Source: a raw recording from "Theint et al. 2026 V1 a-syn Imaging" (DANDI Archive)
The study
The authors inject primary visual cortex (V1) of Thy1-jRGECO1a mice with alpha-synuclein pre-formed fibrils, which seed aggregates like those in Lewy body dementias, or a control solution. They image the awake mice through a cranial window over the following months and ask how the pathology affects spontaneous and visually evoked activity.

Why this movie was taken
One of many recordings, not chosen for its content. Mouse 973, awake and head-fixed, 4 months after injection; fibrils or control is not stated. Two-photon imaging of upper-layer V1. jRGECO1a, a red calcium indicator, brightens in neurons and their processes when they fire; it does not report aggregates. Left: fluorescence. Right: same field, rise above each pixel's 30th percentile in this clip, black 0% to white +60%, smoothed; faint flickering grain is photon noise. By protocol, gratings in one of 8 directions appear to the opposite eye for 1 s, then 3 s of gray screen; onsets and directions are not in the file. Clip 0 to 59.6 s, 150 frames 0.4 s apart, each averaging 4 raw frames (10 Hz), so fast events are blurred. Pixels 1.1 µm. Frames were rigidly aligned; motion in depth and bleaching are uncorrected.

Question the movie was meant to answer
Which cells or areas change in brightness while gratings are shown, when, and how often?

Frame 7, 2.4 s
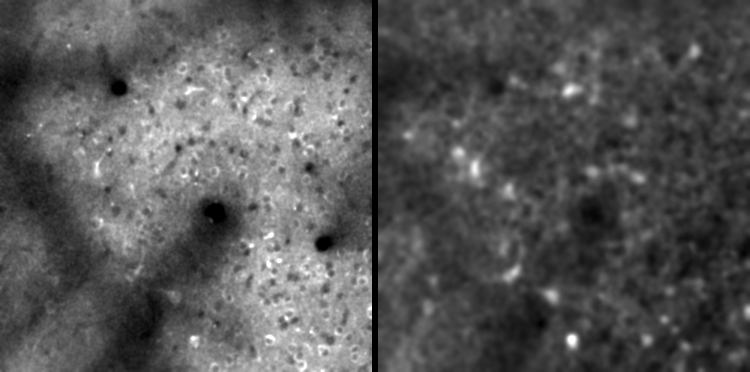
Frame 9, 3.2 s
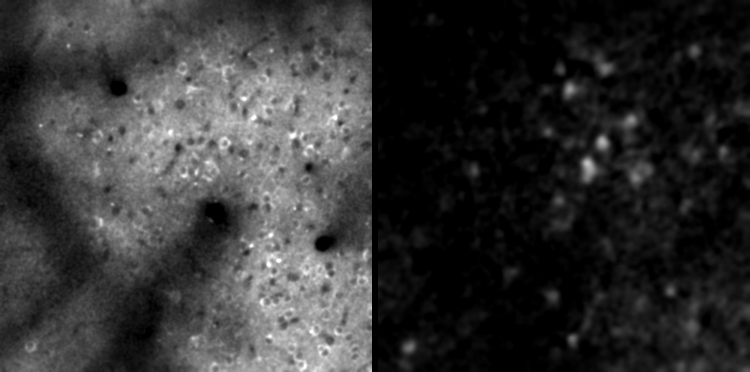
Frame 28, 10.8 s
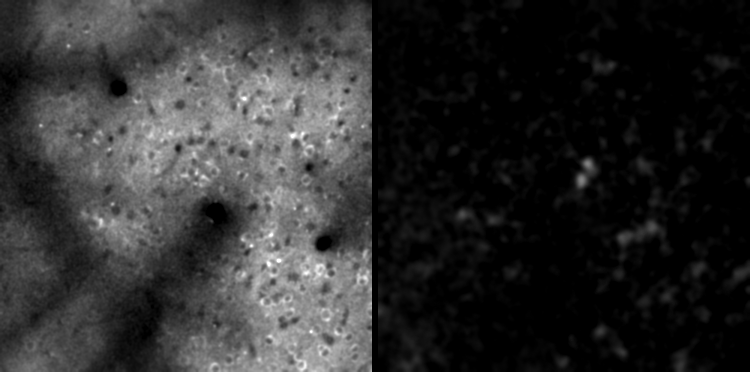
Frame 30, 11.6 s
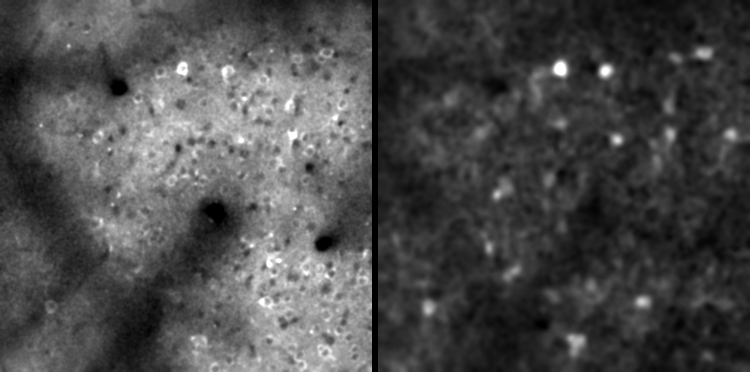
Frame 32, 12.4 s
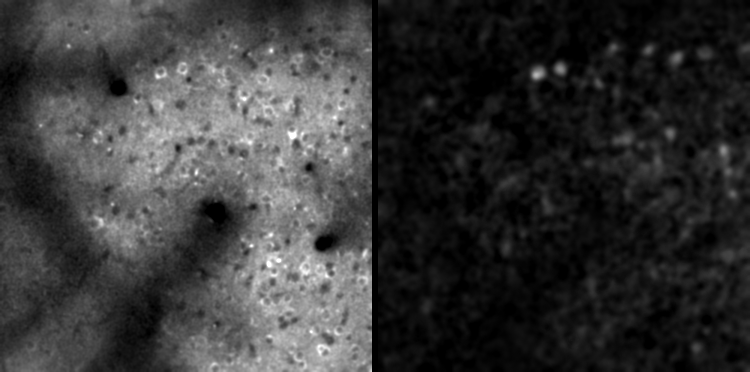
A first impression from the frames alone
The six large neuropil rises repeat with a 32 s (8-trial) period, as if 8 directions ran in a fixed order. The strong rises begin at 2.4, 14.4 and 22.4 s, then at 34.4, 46.4 and 54.4 s. Each of the last three is 32.0 s after its counterpart, within one 0.4 s frame. If trials are counted from 2.4 s, the strong ones are 0, 3, 5, 8, 11 and 13, which are positions 0, 3, 5 twice over in an 8-trial cycle. Weaker trials agree in part: a rise at both 10.4 and 42.4 s, and no large rise at 6.8/38.8 or 26.4/58.4 s. The protocol has 8 directions at 4 s per trial, so a fixed repeating order would give 32 s; the order is not stated. Earlier notes found only multiples of 4 s. If real, the rise, or the cortical shift that comes with it, depends on which stimulus was shown and not only on random arousal. This is post hoc: with 3 strong trials among the 7 in each half, an exact match by chance is 1 in 35 before allowing for the choice of lag.

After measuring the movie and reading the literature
Which cells respond repeats every eight gratings
In one mouse, in both of its grating recordings, the same pattern of visual-cortex cells tends to return every 32 seconds, as expected if the eight gratings ran in one fixed repeating order; whether the whole-field brightening also depends on the grating is not shown.

No stimulus log is available and the full recordings could not be used, so a fixed order of gratings is an inference from about seven trial pairs per movie.

The first reader saw six strong brightenings of the field in three pairs 32 s apart and guessed that eight directions were cycling. The times are right: 3 of 3 listed pairs match to the frame. The list is selective, though. A rise at 11.6 s is larger than five of the six and has no partner at 43.6 s. Rise size repeats at eight trials with r = 0.71, but p is 0.09 after allowing for choice among eight lags, and the whole-field step repeats in none of the 3 other grating movies. The brightness evidence alone does not establish the claim.

Which cells respond is a better test, because V1 neurons are direction-tuned (shown in this mouse line in PMC6181368). After removing smooth background, the global signal and the average 4 s response, trials eight apart are more alike than trials seven or nine apart (p = 5e-5). With image similarity to the mean, a proxy for depth shift, also regressed out, 6 of 7 pairs exceed the median of other lags, and the four pairs without a listed strong rise show the effect by themselves (p = 0.005). Of 150 bright spots, 22 repeat individually, against 7 expected. The second session of the same mouse agrees (7 of 7 pairs; 26 of 150 spots). Mouse 904 agrees in the field pattern (6 of 7 pairs, p = 0.0003) but not in the spot count (12 of 150). Mouse 122 is not confirmed (p = 0.20). Two of 2 black-screen movies show no significant repeat (p = 0.32 and 0.09).

So a fixed, repeating order is very likely for mouse 973, likely for 904 and undecided for 122. That grating direction is the cause is inferred. Whether the whole-field rise is direction-dependent is about even, and whether it is neuropil calcium or a brief depth shift is untested: image similarity falls a little at strong rises.

Processing could not readily make an eight-trial repeat. Averaging four 10 Hz frames gives exactly ten frames per 4 s trial and treats every trial alike; one 60 s excerpt was decoded, no frame duplicates the one 32 s later, and the display baseline was not used. The excerpt does limit the count of pairs, which makes chance matches in brightness easier.

The biology is ordinary: tuned responses to a cycled stimulus. Field-coherent visual neuropil is in PMC5519560. What remains new is a practical point for data users in mouse 973. The source paper could not be opened. The stimulus log and the full recordings, with eye and body video, would decide both parts.

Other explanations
Chance alignment of arousal bursts: remains open for the brightness rises (corrected p = 0.09; about 40%); under 3% for the cell pattern in 973.
Randomised or block-shuffled order: predicts no excess at exactly 8 trials over 7 and 9; unlikely for 973 and 904; not excluded for 122.
The six rises alone create the pattern repeat: refuted in the main movie, the 4 other pairs show it (p = 0.005).
Slow 32 s rhythm of animal or microscope: not seen in the black-screen movies (2 of 2); under 3%.
Repeated or spliced frames: no frame equals the one 32 s later (smallest difference 26.1 units against a mean of 31.1 between adjacent frames); excluded.
Direction-dependent shift in depth: open for the whole-field rise (about 30%); for the cell pattern less likely because it survives regressing out image similarity, which is only a proxy for depth. The undershoot map is not the inverse of the rise map (r = +0.33).
Monitor light leak: the rise is 26 units in dim and 66 in bright pixels, not uniform; about 5%. Vessel cores are clipped at the display floor, so they do not test it.

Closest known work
Nearest opened: PMC6181368 (passages). Same indicator line and area; V1 cells give tuned, repeatable responses to gratings in eight directions (5 trials). Differs: anaesthetised, no analysis of order in the passages read. What is left as new is only that the order in these files can be recovered from the cells, a fact about the protocol and not new biology.
PMC5519560 (opened, passages): visually driven V1 neuropil, coherent and more reliable than somata; 6 conditions in pseudo-random order, other indicators.
PMC9981605 (opened, passages): rotating predictable or random gratings in mouse V1; order manipulated on purpose.
PMC9905016 (abstract only): sound-evoked V1 activity predicted by small body movements; a lead for the movement rival.
PMC10849505 (abstract only): V1 sequence learning; not tested here.

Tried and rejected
A first trial-vector test assuming onsets at multiples of 4 s was weaker (973: p = 0.008 and 0.17; 904: 0.14; 122: 0.10); response phase differs between movies, so it was replaced by a phase-free test. The plain trial permutation gives p = 0.024 for black-screen mouse 408 because similarity drifts with lag; with the trend removed 0.15 or 0.09. By the same trend mouse 122 falls from p = 0.001 to 0.029 and 0.20, so I no longer count it. In the frame-wise curve of a check, subtracting the phase mean depresses all 4 s lags, so its highest lag is not 32 s (22.8 s main, 31.6 s session two, 30.4 s in 904); only lags that are multiples of 4 s are comparable there. Without that subtraction the top lag is 32.0 s in both 973 sessions and in 904, but 44 s in 122. In the main movie lag 13 (2 pairs) also reaches +0.037. Spots with lag 8 best of lags 4-11: 22.7% and 24%, against 12.5%. Matching the position order of the two 973 sessions by circular shift was inconclusive (best 0.60, next 0.49). The session-two neuropil step (p = 0.034) used a chosen onset frame different from the whole-field one, and its image-similarity step (r = 0.92) is also 0.74 at lag 7; neither is counted.

